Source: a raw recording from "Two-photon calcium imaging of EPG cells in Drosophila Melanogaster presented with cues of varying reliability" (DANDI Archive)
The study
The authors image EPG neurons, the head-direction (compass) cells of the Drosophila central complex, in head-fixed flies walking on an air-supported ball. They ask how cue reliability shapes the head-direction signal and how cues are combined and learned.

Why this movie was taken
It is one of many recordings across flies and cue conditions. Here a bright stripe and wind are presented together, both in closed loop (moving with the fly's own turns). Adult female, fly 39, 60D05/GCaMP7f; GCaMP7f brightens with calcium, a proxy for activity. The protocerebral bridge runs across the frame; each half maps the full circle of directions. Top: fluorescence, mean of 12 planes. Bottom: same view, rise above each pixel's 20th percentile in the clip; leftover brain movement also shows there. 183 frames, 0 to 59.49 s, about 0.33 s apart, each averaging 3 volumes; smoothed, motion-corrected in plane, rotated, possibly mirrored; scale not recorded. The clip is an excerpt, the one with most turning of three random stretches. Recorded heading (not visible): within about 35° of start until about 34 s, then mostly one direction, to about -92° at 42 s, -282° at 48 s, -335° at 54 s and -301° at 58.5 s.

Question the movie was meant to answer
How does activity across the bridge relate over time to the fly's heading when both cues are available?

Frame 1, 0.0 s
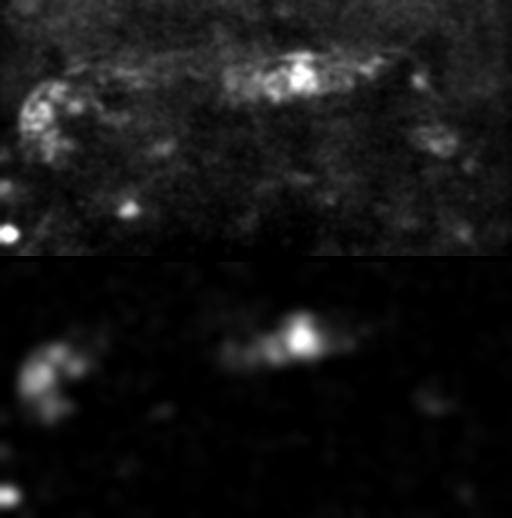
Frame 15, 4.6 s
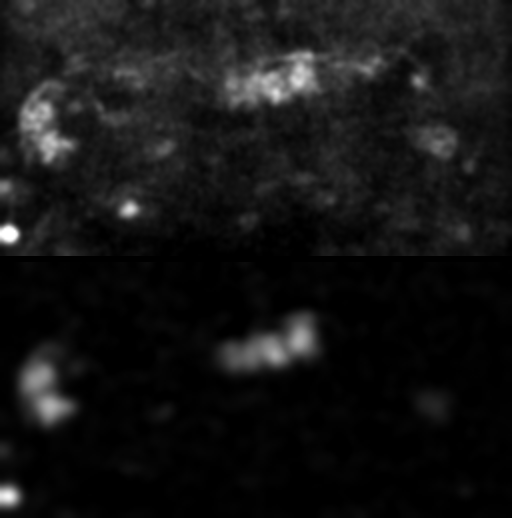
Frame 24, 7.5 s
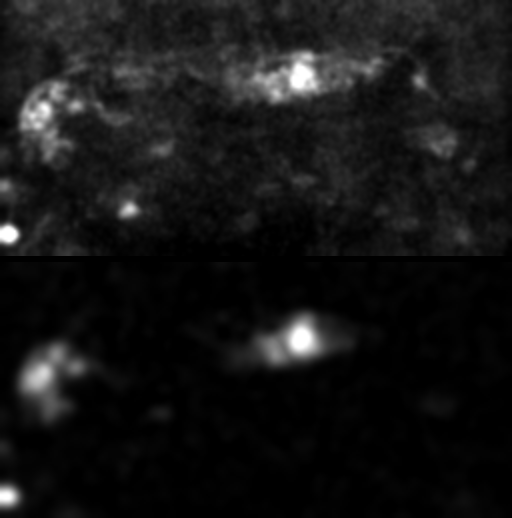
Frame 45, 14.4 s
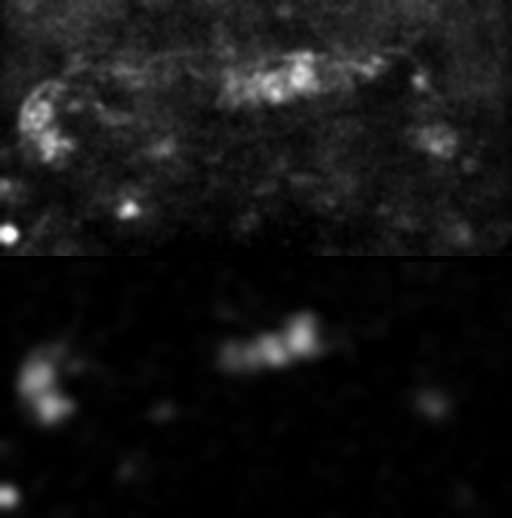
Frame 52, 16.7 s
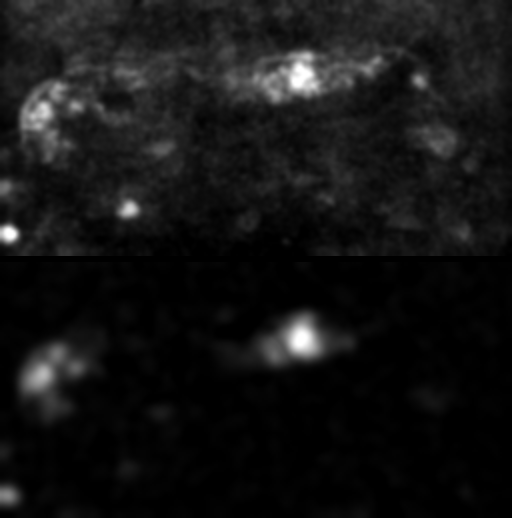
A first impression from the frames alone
Bump gain may depend on heading: the narrow range the fly favoured seems to be spread over a large part of the bridge. Seen: while heading stays near the start, the bumps move one to two glomeruli, often two or three times the recorded turn. By about 37 s they have travelled roughly 110° for about 45° of heading. During 44 to 46 s they move only about half a glomerulus while heading sweeps about 85°. Established: visual input to EPG neurons passes through plastic inhibitory synapses shaped by experience. Inference: the headings this fly occupied for over 30 s may have become over-represented, with rarely visited headings compressed. This is one explanation for the early high gain, the mid-clip lead and the later catch-up together. Against a purely fixed map, the seam-straddling pattern appears at about +25°, +9° and -4°, so some slip must also exist.

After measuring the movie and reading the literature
Fly compass over-turned near the favoured heading
In one recorded minute from one fly, the brain's compass signal moved up to about twice as far as the fly turned while it stayed near its favoured direction and less than the fly turned in a later fast spin, but part of this comes from how the signal is decoded and the rest could be a stretched map or simple drift.

The test the reader's idea most needs, repeated passes through rarely visited headings, cannot be run on this clip, and the only other clip where occupancy could be tested (fly 34) does not support it once step size is allowed for. The mismatch itself is real.

Head-direction cells in the fly bridge carry two copies of one activity bump, which should move one degree per degree turned. Decoding 16 glomeruli, together and by half, gives about 105° of bump for 46° of heading by 37 s, then 27-31° for 74° between 44 and 46 s. Near the favoured heading the fitted gain is 1.95 (1.6-2.6) in both halves. Over nearly a full turn it is 0.94, so ball calibration is not the cause.

Part of this is made by the analysis. A simulated bump with unit gain, decoded the same way, reads 1.1-1.35 early and 0.86-0.93 late, since the baseline is biased where the bump lingers. The excess that remains is smaller, but present. Plane averaging is unlikely to matter, as both halves agree; the 1.5 s heading samples could hide brief turns, and the excerpt was chosen for its turning, which supplies only one sweep.

Why the rest? In this clip gain rises with occupancy beyond step size (permuted-slip p 0.015, shifted-slip p 0.05), and step size adds nothing (p 0.65). A free gain also predicts 0-42 s better than unit gain (17 vs 31°). Against a stretched map, within the first 31.5 s unit gain predicts almost as well (16.0 vs 14.8°), so the case leans on one episode, in which the bump advances at a steady 10.4°/s while heading speed doubles, as drift would.

Gain above 1 over a narrow range appears in 3 of 5 other movies: fly 30 (2.45), fly 38 (one turn only) and fly 34 (1.4, near the decoder's own bias); two were unreadable. In fly 34 the occupancy effect falls to p 0.15 after step size and to nothing for previously held headings (p 0.91), and its bump once swung over 100° with heading still.

I favour a loosely anchored compass with drift and later correction (about 55%, inference), perhaps while two cue maps settle, since the clip starts about 80 s into the paired block. Expansion by occupancy and static distortion from cue tuning or conflict get about 17% each.

Fisher 2022 (PMC9729112) already modelled over-learning of long-held headings. The source paper, in the parts read, reports offset variability but no gain by heading. Only a measurement would be new, and it needs whole sessions.

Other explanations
1. Static map expanded at occupied headings (the reader's idea), about 17%. For: high-minus-low occupancy gain +1.43 here, shifted-slip p 0.026, still present after step size (p 0.015-0.05); previously held headings also predict gain (0.39, p 0.025, shifted p 0.05). Against: fails after step size in fly 34 (p 0.15; prior occupancy p 0.91), the decoder biases in the same direction, most headings passed once. That experience is the cause is untested.
2. Static map distorted for another reason (nonuniform stripe or wind tuning, rear stripe poorly seen, stripe and wind maps out of register), about 17%. For: Fisher 2022 excluded cue positions of 150-210° as probably unseen; the source paper treats cue conflict in this block. Untested: absolute cue position is not given.
3. Gain set by turning speed, about 5%. For: raw gain 2.37 at 4°/s, 0.64 at 37°/s. Against: with occupancy in the model, step size has no effect here (p 0.65) or in fly 34 (p 0.87). Lag alone fails: the bump leads.
4. Measurement alone, about 6%. Decoder bias contributes (unit gain read as 1.1-1.35 early, 0.86-0.93 late) but does not reach 2.3 or 0.64. Heading sampled every 1.5 s and smoothed could hide brief turns, but the slow 30-37 s rise is well sampled. Heading scale is unchecked for flies 30 and 38.

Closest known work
PMC9729112 (Fisher 2022; opened): nearest. Its model, driven by real fly paths, gives irregular ER-to-EPG weights because the fly 'over-learns' the cue location tied to a long-held heading; the discussion says continuous learning would progressively skew the map, and it proposes dopamine gating against this. Same: the idea that occupancy distorts the map. Differs: in the passages read it is a model of weights, not a measured bump gain by heading. What is left as new is only that measurement, which this clip does not settle.
PMC12321575 (source paper; opened): same recordings, offset variance and plastic synapses; no local gain found.
PMC5328262 (opened at keyword passages): plasticity remaps spacing as well as offset, so a 270° arena fills the whole ring; due to arena geometry, not occupancy.
PMC5440168 (opened at keyword passages): slopes of heading change against bump change, and velocity saturation in a model; not occupancy.
PMC10060160 (seen in search only, not opened): head-direction drift and reorientation in mice.

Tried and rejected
- Needed but not possible here: repeated passes through the rarely visited headings in this fly, absolute cue position, full-rate heading, the whole session.
- Z-scored normalisation inflated the early slope to 2.8; not relied on.
- Wind-only clip of the same fly: too dim, halves disagree even in sign; rejected as a test.
- Unwrapped slopes for weak-bump clips are unreliable, so circular fits on active frames were used.
- A pure random walk gives a slope of at least 1.6 in about a third of runs, but with the observed correlation in only 1-6%.
- The first occupancy nulls ignored step size and were one-sided; a check adds both and weakens fly 34. The decoder-bias simulation was done only for the main clip's geometry; it shrinks the early gain.
- The raw rank correlation of gain with step size in this clip (-0.64) disappears once occupancy is included.
- Searches for occupancy-dependent over-representation in fly compass cells returned models but no measurement. Open-access search may miss closed papers.

